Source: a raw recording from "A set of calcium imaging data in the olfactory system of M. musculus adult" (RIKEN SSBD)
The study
Two-photon GCaMP imaging at several stages of the olfactory system in living mice, comparing activity during nasal airflow and during odors at several dilutions.

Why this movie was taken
It is one trial of a concentration series with valeraldehyde, benzaldehyde and no-odor blanks. This trial is valeraldehyde 1:8100 (name and dilution inferred from the file label). The mouse is tracheotomized, with artificial sniffing at one cycle per 0.6 s (inferred). GCaMP3 (brighter when calcium rises) is in olfactory bulb mitral/tufted cells, probably their dendrites in glomeruli (inferred). Both panels show the same 437 x 24 µm strip, 0.66 µm per pixel. Top: fluorescence in gray, lightly smoothed. Bottom: dF/F against the mean of 48-53 s, blurred by 4 µm: black no change, red +30%, yellow +80%, white +150% or more, blue -25%, cyan -50%. Each of 207 frames averages 3 scans, 0.106 s apart, covering 48.0-69.9 s of a 73 s recording. Stimulus times were not recorded; odor onset near 55 s is inferred from sampled trials of the series. Offset is not subtracted, and motion and bleaching are not corrected. The trial was not chosen for what it shows and may be uneventful.

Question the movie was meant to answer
Does fluorescence in this strip change during the trial at this odor dilution, and if so when, where and in which direction?

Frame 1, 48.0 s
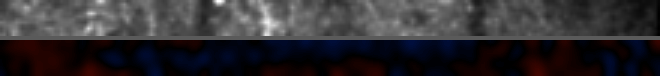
This strip probably crosses several glomeruli of the olfactory bulb, where mitral and tufted cells spread the dendritic tufts that carry GCaMP3. In the mouse, each glomerulus collects axons from sensory neurons expressing one odorant receptor. Those axons release glutamate onto the tufts, calcium enters through glutamate receptors and voltage-gated channels, and GCaMP3 brightens. Periglomerular and short-axon cells inhibit the same circuit, so an odor can also lower calcium in some glomeruli. Many sensory neurons respond to the pressure of airflow as well, so the artificial sniffs, one every 0.6 s, may already drive these tufts before any odor arrives. The experiment asks whether dilute valeraldehyde, an aliphatic aldehyde, changes that activity, and in which glomeruli.

For now the dendrites appear to be at their pre-odor baseline. Resting GCaMP3 shows a dense, mottled neuropil with a few brighter spots and streaks, perhaps thicker dendrites or cell bodies, and dark gaps that could be vessels or borders between glomeruli. The dF/F departs only weakly from the baseline mean, in patches of both signs, and no compact domain stands out as active. These patches could be sniff-linked calcium, small tissue movements or photon noise; one frame cannot separate them.

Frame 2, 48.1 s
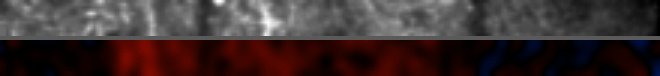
Mitral and tufted dendrites across the middle of the strip probably took up calcium together, well before the expected odor. Within one 0.1 s frame, GCaMP3 moved from slightly below its baseline mean to roughly 8-18% above it over more than 200 µm, most strongly around the thin process and more weakly toward the dark gap. Mouse glomeruli have a median effective diameter of about 78 µm (PMC12686850), so this span could hold about three. The tissue beyond the dark gap stays near baseline, as does most of the opposite end.

A sniff could do this: a pressure pulse would excite airflow-sensitive sensory neurons feeding many glomeruli at once, and glutamate release would depolarize their tufts. The bright dendrite-like streak brightens without sideways displacement, which argues against lateral motion, but a shift in depth could still contribute. Repetition every 0.6 s would support sniff coupling; a single step cannot establish it.

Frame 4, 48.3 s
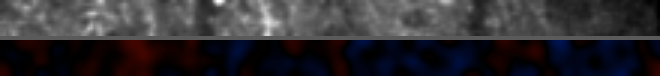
The mitral and tufted tufts lost most of their shared rise almost as quickly as it appeared. GCaMP3 stayed raised for about one more frame, then dropped by some 10 percentage points, reaching baseline or just below it around the streak-like dendrite and next to the dark gap. The neuropil around the thin process, where the rise was largest, is the last to fade, still about 6% up.

The speed is compatible with calcium. GCaMP3 signals in beating heart cells decay in about 0.2 s (PMC4630588), and a resting tuft that already carries calcium can lose a tenth of its fluorescence in 0.1 s as calcium is pumped out or buffered. The pattern of processes stays in register as the signal falls, so sideways motion is not the cause. A brief shift of the focal plane from heartbeat or breathing remains possible. No odor response is expected yet.

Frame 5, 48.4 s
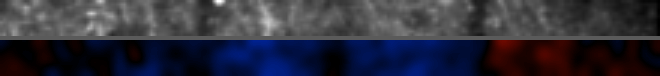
The tufts on either side of the dark gap now change in opposite directions. GCaMP3 sinks to roughly 5-12% below its baseline mean across the middle of the strip, least around the thin process; just beyond the gap it rises by about 10%, with a sharp step at the gap itself. That step supports reading the gap as a border between glomeruli, whose receptor-specific inputs could follow the sniff with different delays.

The trough comes about 0.3 s after the shared rise, half a sniff cycle, which would fit a sniff rhythm. It need not mean inhibition, because the reference averages peaks and troughs together, so any oscillating tuft must dip below it. Movement remains an alternative: the processes do not slide sideways, but a tilt in depth could brighten one region while dimming another. A renewed rise in the middle near 48.7-48.8 s would favour a sniff-locked source, neural or mechanical.

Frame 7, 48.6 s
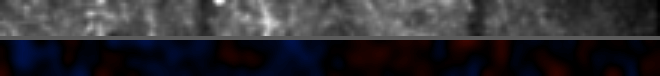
The tufts on both sides of the dark gap return toward baseline together. The middle stayed about 10% low, and the tissue beyond the gap about 10% up, for one more frame. By 48.6 s both departures had largely gone, leaving weak patches of either sign.

Recovery in the middle could reflect new calcium entry at the start of the next sniff, while the tufts beyond the gap, half a cycle out of step, lose theirs. Two groups of glomeruli following the same sniff with a half-cycle delay must cross baseline at the same moment, so the shared timing does not by itself favour movement. In anesthetized rodents mitral and tufted cells fire in phase with breathing even without odor (PMC5179112). Tissue rocking in depth could still brighten one side while dimming the other. The timing fits a 0.6 s rhythm, but that alone does not separate sniff-driven calcium from sniff-locked movement.

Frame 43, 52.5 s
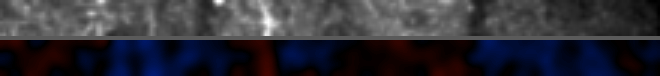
The tufts follow the sniff and show no sustained excitation over these four seconds, as expected before the odor. GCaMP3 swings by about 10% either way across the middle of the strip, once every 0.60 s, matching the inferred sniff. In the latest cycle it peaked near 51.7 s, sank to about 8-15% below baseline by 52.0-52.1 s while tissue beyond the gap rose by 7-9%, and peaked again at 52.4 s. Tissue beyond the gap keeps this half-cycle lag on every sniff.

The stretch around the thin process, on the far side of the second dark gap, is less regular: its peaks ranged from about 6% to 25%, and it missed the one at 52.4 s although the streak-like dendrite next door did not. A neighbour that skips a shared pulse suggests a separate glomerulus whose input varies from sniff to sniff. The processes do not move sideways with the rhythm, so sniff-driven calcium is now likelier, although a local change in depth is not excluded. An odor response would have to outlast or exceed this swing.

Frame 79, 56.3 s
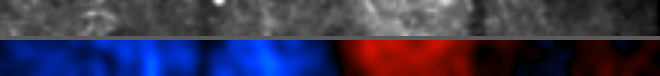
One glomerulus is now excited while all the tufts on the streak-like dendrite's side are suppressed, both changes starting within the sniff that began near 55.1 s. In a domain about 80 µm wide, ending at the dark gap, GCaMP3 jumped from baseline to 35% above it at 55.2 s and nearly 50% at 55.3 s, fell to 10%, then rose again to almost 70% at 56.0 s before easing to about 30% by 56.3 s. Valeraldehyde probably activates this glomerulus's receptor, with each sniff delivering a pulse of glutamate. Tissue beyond the gap keeps only its small swing.

Before this, the streak's tufts had been peaking unusually high, 20-25% between 52.9 and 54.1 s, while those around the thin process mostly stayed low. From 55.2 s the thin-process tufts fall to about 30% below baseline, the streak's tufts to 20-29%, and the far end to 15-25%. The thin-process tufts also nearly lose their sniff pulses. Depth movement would leave a dimmer structure still swinging, so the lost rhythm points to lost calcium entry. Periglomerular or short-axon cell inhibition, or weaker airflow-driven input, could explain it. The gap behaves as a glomerular border.

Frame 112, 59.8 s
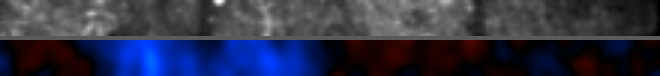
The excited glomerulus is still driven with every sniff but responds less each time, while suppression has lifted from one domain and not the others. Its pulses peaked near 67% at 56.5 s, 50% at 57.1 s, 41% at 57.8 s and about 30% by 58.3-58.9 s; the latest rose from baseline at 59.2 s to about 26% at 59.6 s, then fell to 5% by 59.8 s. Sensory neurons adapting to the odor, or growing feedback inhibition, could produce this run-down. The cycle average remains about 15% raised, so valeraldehyde probably still adds input.

The far end, beyond the looped processes, climbed back to baseline abruptly near 56.6 s and again follows the sniff. The tufts around the thin process stay about 30% low with almost no rhythm. Those around the streak-like dendrite stay about 20% low but keep a reduced pulse in step with the excited glomerulus. Three neighbouring domains thus show release, near-silence and partial suppression at once, which sustained inhibition or reduced input to particular glomeruli explains better than a depth drift.

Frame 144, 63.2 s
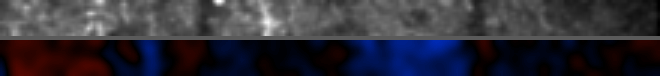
The odor drive has probably ended, and the formerly excited glomerulus drops below its resting level as its suppressed neighbours recover. Its tufts still pulsed to 26% at 60.1 s and 22% at 60.7 s, but the next sniff near 61.2 s barely reached baseline, and GCaMP3 then fell to 24% below it by 61.7 s. It now swings only between about 14% and 27% low, half its pre-odor swing, in the same roughly 80 µm domain.

The streak-like dendrite's tufts return to baseline on that 61.2 s sniff and peak at 17% near 61.9 s; the thin-process tufts are released about one sniff later, in a step near 61.9 s, and pulse again. The far end overshoots by 16-18% around 61.4-62.1 s. Release soon after the last odor pulse strengthens the case that suppression was stimulus-linked, through local inhibition or altered airflow input. The undershoot could come from adapted sensory neurons that respond less to each sniff, presynaptic inhibition of their axons, or potassium currents that hyperpolarize the tufts after strong firing. Bleaching is unlikely to be the main cause, since neighbours brightened.

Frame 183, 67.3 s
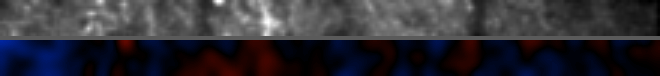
The odor-responsive glomerulus has partly emerged from its undershoot, and its tufts follow the sniff more strongly again. Its cycle average rose gradually, from about 20% low near 63.5 s to about 10% low now. In the latest cycles GCaMP3 peaks near baseline at 66.8 s, dips about 16% at 67.1 s and returns to baseline by 67.3 s. Airflow-driven input may remain weakened, although a small depth shift or some bleaching could add to the deficit. Recovery over a few seconds fits waning receptor adaptation or presynaptic inhibition, but does not tell them apart.

The thin-process tufts, already released from suppression, peaked at 20% near 64.3 s, then missed several sniffs and averaged almost 20% low around 66.8 s. The streak-like dendrite's tufts meanwhile swing regularly, from about 13% above baseline at 66.7 s to 14% below near 67.1 s, in an area about 75 µm wide with sharp edges, supporting a separate glomerulus. The far end peaks about 0.2 s after the streak. Such independent timing suggests different airflow input to each glomerulus, although uneven tissue movement could contribute. No new odor-like excitation appears.

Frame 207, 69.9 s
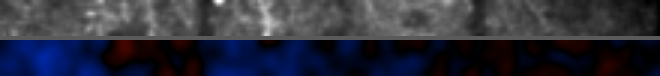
The odor-responsive glomerulus is now close to its resting level, but the strip has not simply returned to its pre-odor pattern. Its pulses reach about 4-6% above baseline on each sniff from 67.9 s, and its cycle average is only about 5% low, so bleaching is a poor explanation for its earlier deficit.

The thin-process tufts remain erratic. They rose to 25% above baseline at 68.6 s within a sharp-edged domain some 55-60 µm wide, missed the next sniff, sank to 25% low at 69.4 s and recovered to 8% above at 69.7 s, with a timing that differs from the streak's and supports a separate unit. Beyond the first gap, GCaMP3 still peaks half a cycle late, but its pulses have grown to about 25% on three successive sniffs, at 68.2, 68.9 and 69.4 s, well above their usual 5-10%. The far end drifts to about 13% low. Stronger airflow-driven input to one glomerulus and weaker input to another could explain these late shifts, as could slow local changes in depth. They show that tufts can wander by this much without an obvious stimulus, so a single trial cannot tie every change to valeraldehyde.

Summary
Each glomerulus gathers sensory axons expressing one receptor onto mitral and tufted tufts, while local interneurons can restrain neighbouring tufts. The strip behaves as five domains with sharp borders, in order: the far end, the thin-process tufts, the streak-like dendrite's tufts, the odor-excited glomerulus, and the tissue beyond the first dark gap. Most are some 55-80 µm wide, about the size of a mouse glomerulus (median 78 µm; PMC12686850). From 48 s they follow a 0.60 s rhythm matching the inferred sniff; tissue beyond the gap peaks about half a cycle after the others. The rhythm is probably mostly airflow-driven calcium: it nearly vanishes in the thin-process tufts during suppression, grows in the excited glomerulus and shrinks in its undershoot. Sideways movement is negligible; depth movement cannot be fully excluded.

Near 55.2 s one domain about 80 µm wide was excited, with pulses of 48%, 68% and 67% that ran down to 22% by 60.7 s. In the same sniff the thin-process tufts fell to about 30% below baseline, the streak's tufts to 20-29% and the far end to 15-25%. The far end recovered by 56.6 s, the streak's tufts near 61.2 s and the thin-process tufts near 61.9 s. The excited glomerulus missed its next pulse at 61.2 s, fell to about 25% low, and climbed back over the following 6-8 s.

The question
Yes, fluorescence changes in both directions, beyond the sniff rhythm. One domain beside the first gap brightens from 55.2 to about 61 s, then sits below baseline. Three domains on its other side dim from 55.2 s, for about 1.4 s at the far end and 6-7 s in the other two. Tissue beyond the gap shows no response during this period; its pulses grow only after 68 s.

Other trials of the series help with cause. At 1:2700 valeraldehyde the same excitation, suppression, release and undershoot recur at the same times. In a blank, the glomerulus is not excited and the streak's tufts are not held down, so those responses are probably due to valeraldehyde. The blank also shows the thin-process tufts dimming by 8-16% from about 55.3 to 59 s and the far end brightening by 20-37%, so part of the change in those two domains may come from valve switching, residual odor or airflow. One trial of each cannot settle repeatability or dose dependence, and odor onset is inferred.

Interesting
1. Suppression almost abolishes the sniff rhythm in the thin-process tufts, yet leaves about half of it in the streak's tufts. Inhibition and excitation begin within about 0.1 s of each other, too close to order. Local inhibition or loss of airflow-driven input could silence one glomerulus more than the next. The difference is secure, its cause unknown. GABA receptor blockers, and imaging of calcium or glutamate release in sensory axons, would separate these.

2. The excited glomerulus ran down during the odor and undershot for seconds afterward while its neighbours recovered. Adapted sensory neurons, presynaptic inhibition or potassium currents could leave it less sensitive to airflow. The undershoot also follows 1:2700 and is absent from the blank. Imaging sensory axons, with GABA-B or dopamine D2 receptor blockade, would help locate it.

3. Tissue beyond the gap swings half a cycle late, but in a benzaldehyde 1:900 trial it is strongly excited and then pulses nearly in step with the excited glomerulus. Its opposite phase is therefore unlikely to be simply mechanical; it may be a glomerulus whose airflow input arrives late and whose timing an odor can reset. Confidence is moderate. Varying the sniff rate while recording a calcium-insensitive fluorophore would test this, and would also show why thin-process tufts skip some sniffs.

